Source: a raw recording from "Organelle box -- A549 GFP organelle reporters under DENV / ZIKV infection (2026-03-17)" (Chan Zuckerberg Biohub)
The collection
Live A549 human lung adenocarcinoma cells, each well carrying one GFP-tagged organelle marker, were imaged in 3D every 6 h on a spinning-disk confocal. There were two uninfected control wells, a Dengue virus well and a Zika virus well for this marker. It is a systematic collection, and this field was not chosen for what it shows.

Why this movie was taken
It is one of 9 fields from the Dengue well, C1. Left: GFP-tagged NPM1, a nucleolus marker, as a maximum projection that may not span the whole cell depth. Right: label-free phase, one plane, reconstructed from brightfield. Scale 0.353 µm per pixel. Five frames, at 0, 6, 12, 18 and 24 h after the first; filming began a few hours after virus was added, exact delay and dose not given. No channel reports which cells are infected. Cells can move, divide or detach unseen between frames. GFP is shown with gamma 0.7 and fixed contrast, so the brightest parts can saturate; bleaching, drift and focus are uncorrected. Fields of one well may overlap and are not independent replicates.
Question the movie can help address: over 24 h in the Dengue well, do the NPM1 signal, the nuclei or the cells' number and appearance change, and does any change differ from the uninfected wells?

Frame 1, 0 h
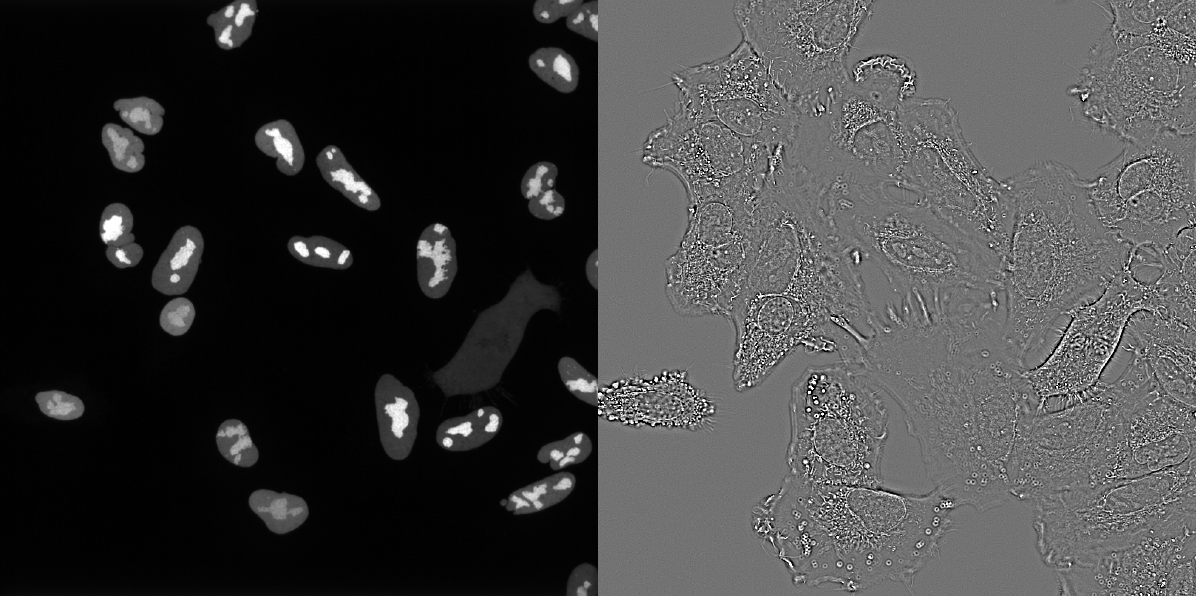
These A549 cells are aneuploid lung carcinoma cells, and GFP-tagged NPM1 marks the granular outer layer of their nucleoli, where ribosomal subunits mature. NPM1 concentrates there by binding rRNA and arginine-rich proteins [PMC4786410], but it exchanges with a nucleoplasmic pool, so its layout reflects ribosome production and nuclear stress. Dengue virus copies its RNA on ER membranes in the cytoplasm, although its capsid protein is known from other work to reach nucleoli; nucleolin is its reported partner there, while NPM1 binding is reported for the related Japanese encephalitis capsid [PMC7168633]. The experiment asks whether infection disturbs this compartment or the cells' survival.

At this point, a few hours after virus was added, nucleoli look active and intact: most nuclei hold one to several large, irregular NPM1 bodies about five times brighter than the nucleoplasm. A few nuclei on the left and lower side concentrate NPM1 only two- to threefold, with a brighter nucleoplasm and dimmer nucleoli but a similar total, so they differ in how NPM1 is shared out more than in tag level. Several nuclei are lobed or deeply notched, which is common in this line.

One cell is in mitosis. Its NPM1 fills the whole cell body, with no nucleolus or nuclear boundary, except for an irregular central patch where the condensed chromosomes probably exclude it. The cell has retracted on fine fibres while staying elongated, and its total NPM1 is close to that of a typical interphase nucleus, as expected if nucleoli have simply dispersed. Nothing here identifies infected cells.

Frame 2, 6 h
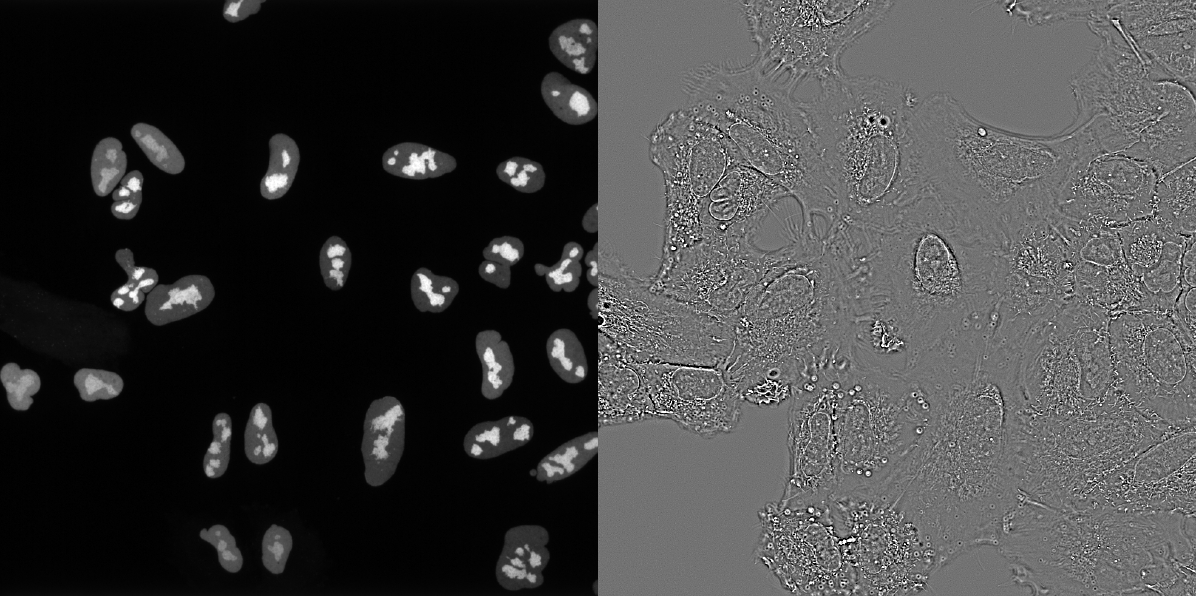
The culture is still growing: dividing cells are adding nuclei, with no sign of a general nucleolar stress response. Nuclei in view rise from roughly 25 to 30, although migration contributes. At the lower edge, one nucleus has been replaced by two smaller ones, each with about half its NPM1 signal, in adjoining, still contracted cells whose cytoplasm keeps a faint NPM1 haze. They are probably recent daughters still re-importing NPM1, and both have already rebuilt nucleoli, so rRNA transcription has probably resumed. Just above them, another single nucleus has become two of similar size in neighbouring cells with the same droplets; this pair may have divided earlier in the interval, since each nucleus already carries nearly a full NPM1 signal.

Elsewhere NPM1 remains in large, irregular bodies rather than rounding up or leaking into the nucleoplasm, as happens in other work when rRNA synthesis is blocked. One nucleus is strikingly multilobed, but lobing was present at the start.

The mitotic cell seen at 0 h is gone from its place, and extra small, lobed nuclei now lie nearby; some may be its daughters, though they cannot be followed across six hours. A well-spread cell cut off by the left edge shows a fainter whole-cell signal. Its nucleus is not in view, so recent division, NPM1 leakage and autofluorescence all remain possible. Early infection could be silent here.

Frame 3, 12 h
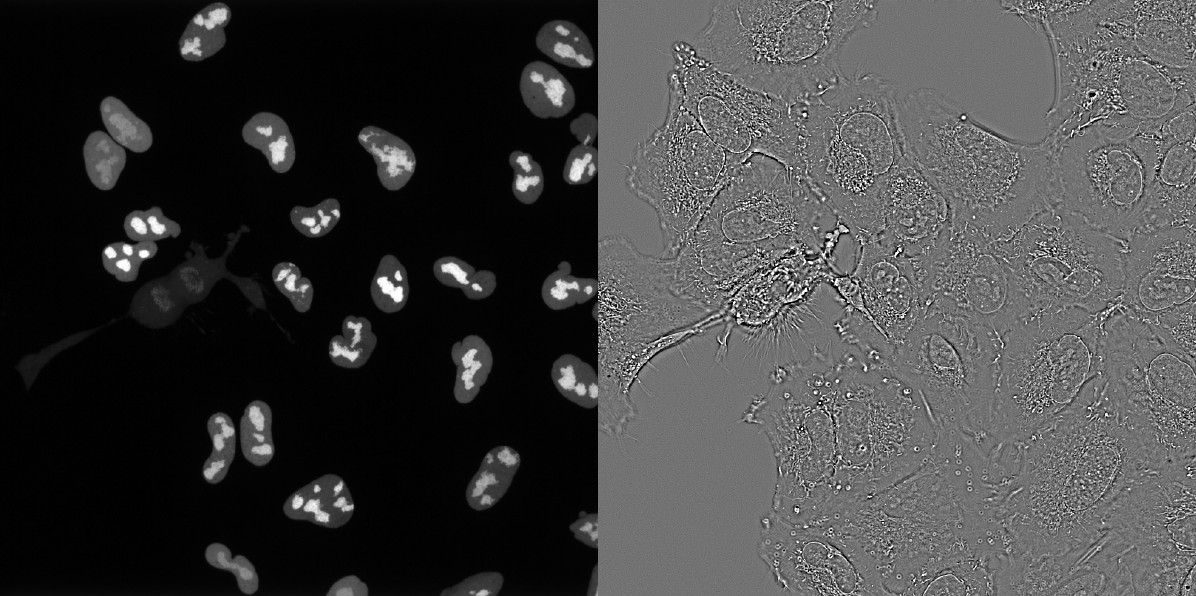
A cell is caught finishing mitosis, while the culture as a whole holds steady with no shared nucleolar response to Dengue visible by 12 h. In the left half, one contracted cell has NPM1 through its body and two facing, finely textured masses inside it, with a slight waist between them. These are probably the two separated chromosome sets in late anaphase or telophase, brighter because NPM1 and other nucleolar proteins coat chromosomes in mitosis [PMC4032110] and then return as nuclei reform. The large nucleus that lay there at 6 h is gone, so that cell is probably the parent. Its long tail, branched processes and retraction fibres show a cell that drew in while still anchored rather than rounding up fully, as the 0 h mitotic cell also did.

About 30 nuclei are still in view, so the earlier rise has paused. Two nuclei at the left edge are gone and a gap has opened there; their cells may have migrated out or detached. Most nuclei keep large, ragged NPM1 bodies over a dim nucleoplasmic pool, consistent with continuing ribosome production. A close pair of small nuclei at left holds brighter, rounder bodies, but similar ones were there at 6 h. Two neighbouring upper-left nuclei still concentrate NPM1 only about twofold, as they did at the start, so this is a lasting trait of those cells and not a new response.

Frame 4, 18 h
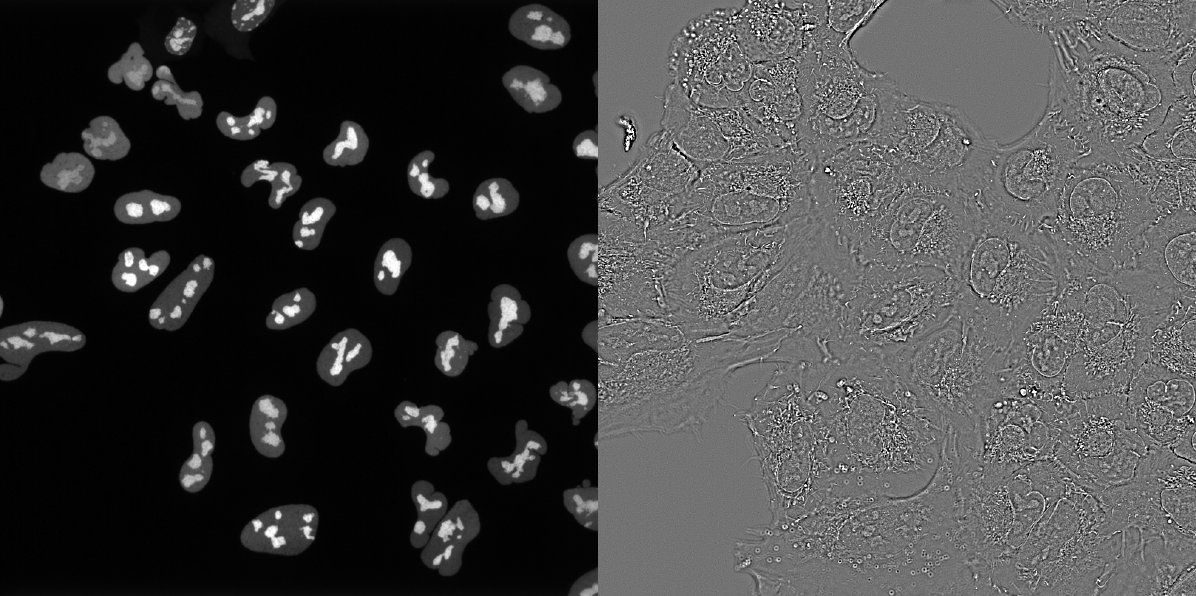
The culture is growing again, so the plateau I noted at 12 h was temporary: nuclei in view rise from about 30 to 38, and cells now cover the gap beside the dividing cell. Division is directly supported. Two nuclei at the top edge carry many fine NPM1 speckles beside larger bodies, and a faint NPM1 haze surrounds each in its own cell. They are probably sister nuclei in early G1, gathering NPM1 from small prenucleolar bodies into new nucleoli while the last cytoplasmic NPM1 is re-imported.

Where two low-contrast nuclei sat at upper left there are now four that share their weak nucleoli and bright nucleoplasm, as if both cells had divided and passed the trait on, although those mitoses fell between frames and migration adds cells too. Two of the four are already multilobed.

The cell in telophase at 12 h has left that state, but its daughters cannot be picked out with certainty; one large elongated nucleus now occupies its place. Across the field NPM1 remains in large, irregular bodies with little nucleoplasmic increase, arguing against a general block in rRNA synthesis. Deeply lobed nuclei look more common, possibly from recent divisions or crowding; only the uninfected wells could link this to Dengue.

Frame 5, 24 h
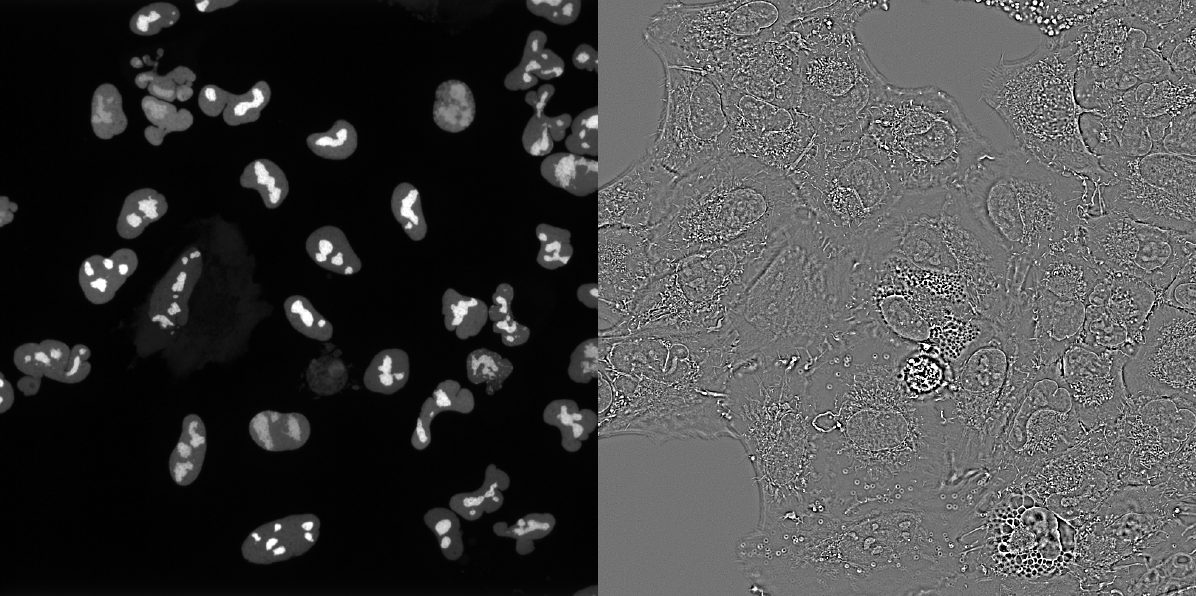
Overt cell damage now appears in a few cells, while most of the culture keeps intact nucleoli and growth slows, with nuclei in view near 41. A rounded, coarsely granular cell near the centre carries only faint, diffuse NPM1 with small fragments around it, so it is probably dying. Beside it, and at lower right, cytoplasm is packed with vacuoles or droplets; the lower-right nucleus still holds compact nucleoli. Dengue could contribute, but so could crowding, stress or imaging.

The elongated nucleus in the left half, free of haze at 18 h, now sits in a faint whole-cell NPM1 signal. Its nucleoplasm has dimmed by about a third and the nucleus has lost about a fifth of its signal while neighbours have not, and small NPM1 fragments lie at its lower tip. The cell is spread and its string of nucleoli persists, so mitosis does not explain this. NPM1 has probably leaked from the nucleus, as after a nuclear envelope rupture, although an overlapping cell is not excluded.

The low-contrast upper-left group now includes a cluster of lobes and micronucleus-like pieces, so my reading of clean divisions there looks too simple; faulty chromosome segregation or nuclear fragmentation is possible. One round nucleus at upper right has NPM1 spread through it in patches, possibly entering mitosis.

Only the uninfected wells can show whether such damage exceeds background.

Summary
NPM1 gathers in the outer layer of nucleoli, where ribosomal subunits mature, and exchanges with a nucleoplasmic pool, so its layout reports ribosome production and nuclear stress. Dengue copies its RNA on cytoplasmic ER membranes, so it could in principle alter cells before nucleoli. Throughout, most nuclei held large, irregular NPM1 bodies about five times brighter than the nucleoplasm. Nuclei in view rose from about 25 to 30 by 6 h, held at 12 h, reached about 38 at 18 h and about 41 at 24 h; division and migration both contributed. The tag caught stages of division: dispersed NPM1 around an NPM1-poor chromosome patch at 0 h, probable daughters at 6 h, two separated chromosome sets in one cell at 12 h, and speckled, hazy early-G1 nuclei at 18 h. Deeply lobed nuclei became commoner from 18 h. At 24 h one rounded, granular cell was probably dying, two cytoplasmic regions were packed with vacuoles or droplets, a low-contrast cluster held micronucleus-like pieces, and one spread cell had probably leaked NPM1 from its nucleus.

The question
Partly. NPM1 showed no general loss, rounding or leakage: the median nucleolus-to-nucleoplasm ratio stayed at 5.2–5.6 here, and it did not fall over time in two other Dengue fields or three uninfected fields. Saturation and projection limit this measure. Nuclei increased about 1.7-fold across the three Dengue fields and 1.8-fold across the uninfected ones, so net growth did not visibly differ. Whole-cell NPM1 and speckled sister nuclei occurred in uninfected wells too, as normal division. Strongly indented nuclei made up 24 of 72 in the Dengue fields at 24 h against 12 of 80 uninfected, but 16 of 72 against 14 of 69 at 18 h, and one uninfected field reached a third. That is a possible late difference, not an established one: there is one Dengue well, fields may overlap, and infected cells are unmarked.

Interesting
1. Nuclear lobing may be commoner in the Dengue well at 24 h. In other work Zika draws actin, tubulin and vimentin around the nucleus [PMC10766649], which might indent it, but crowding or faulty divisions could too, and uninfected fields also have lobed nuclei. Low confidence; score shape blind across more wells, then stain for viral envelope protein, vimentin and lamin.

2. Two heavily vacuolated cytoplasms appear at 24 h, the lower-right one around a nucleus with compact nucleoli. Droplet-filled cells also occur in uninfected fields at 24 h, though their droplets looked smaller than the largest vacuoles here. This could be ER or endosome swelling, or lipid storage; the cause is not shown. Test with ER, lysosome and lipid-droplet dyes plus viral staining and closer time points.

3. Whole-cell NPM1 signal has more than one cause. At 0, 12 and 18 h it fits mitosis and early G1. At 24 h it surrounds an interphase nucleus whose own signal fell by about a fifth, with nucleoli still present, which favours leakage through a damaged envelope over an overlapping cell. Moderate confidence; the faint cell at the left edge at 6 h stays unexplained. Check the 3D stack, image every 10 minutes, and add a nuclear envelope marker.

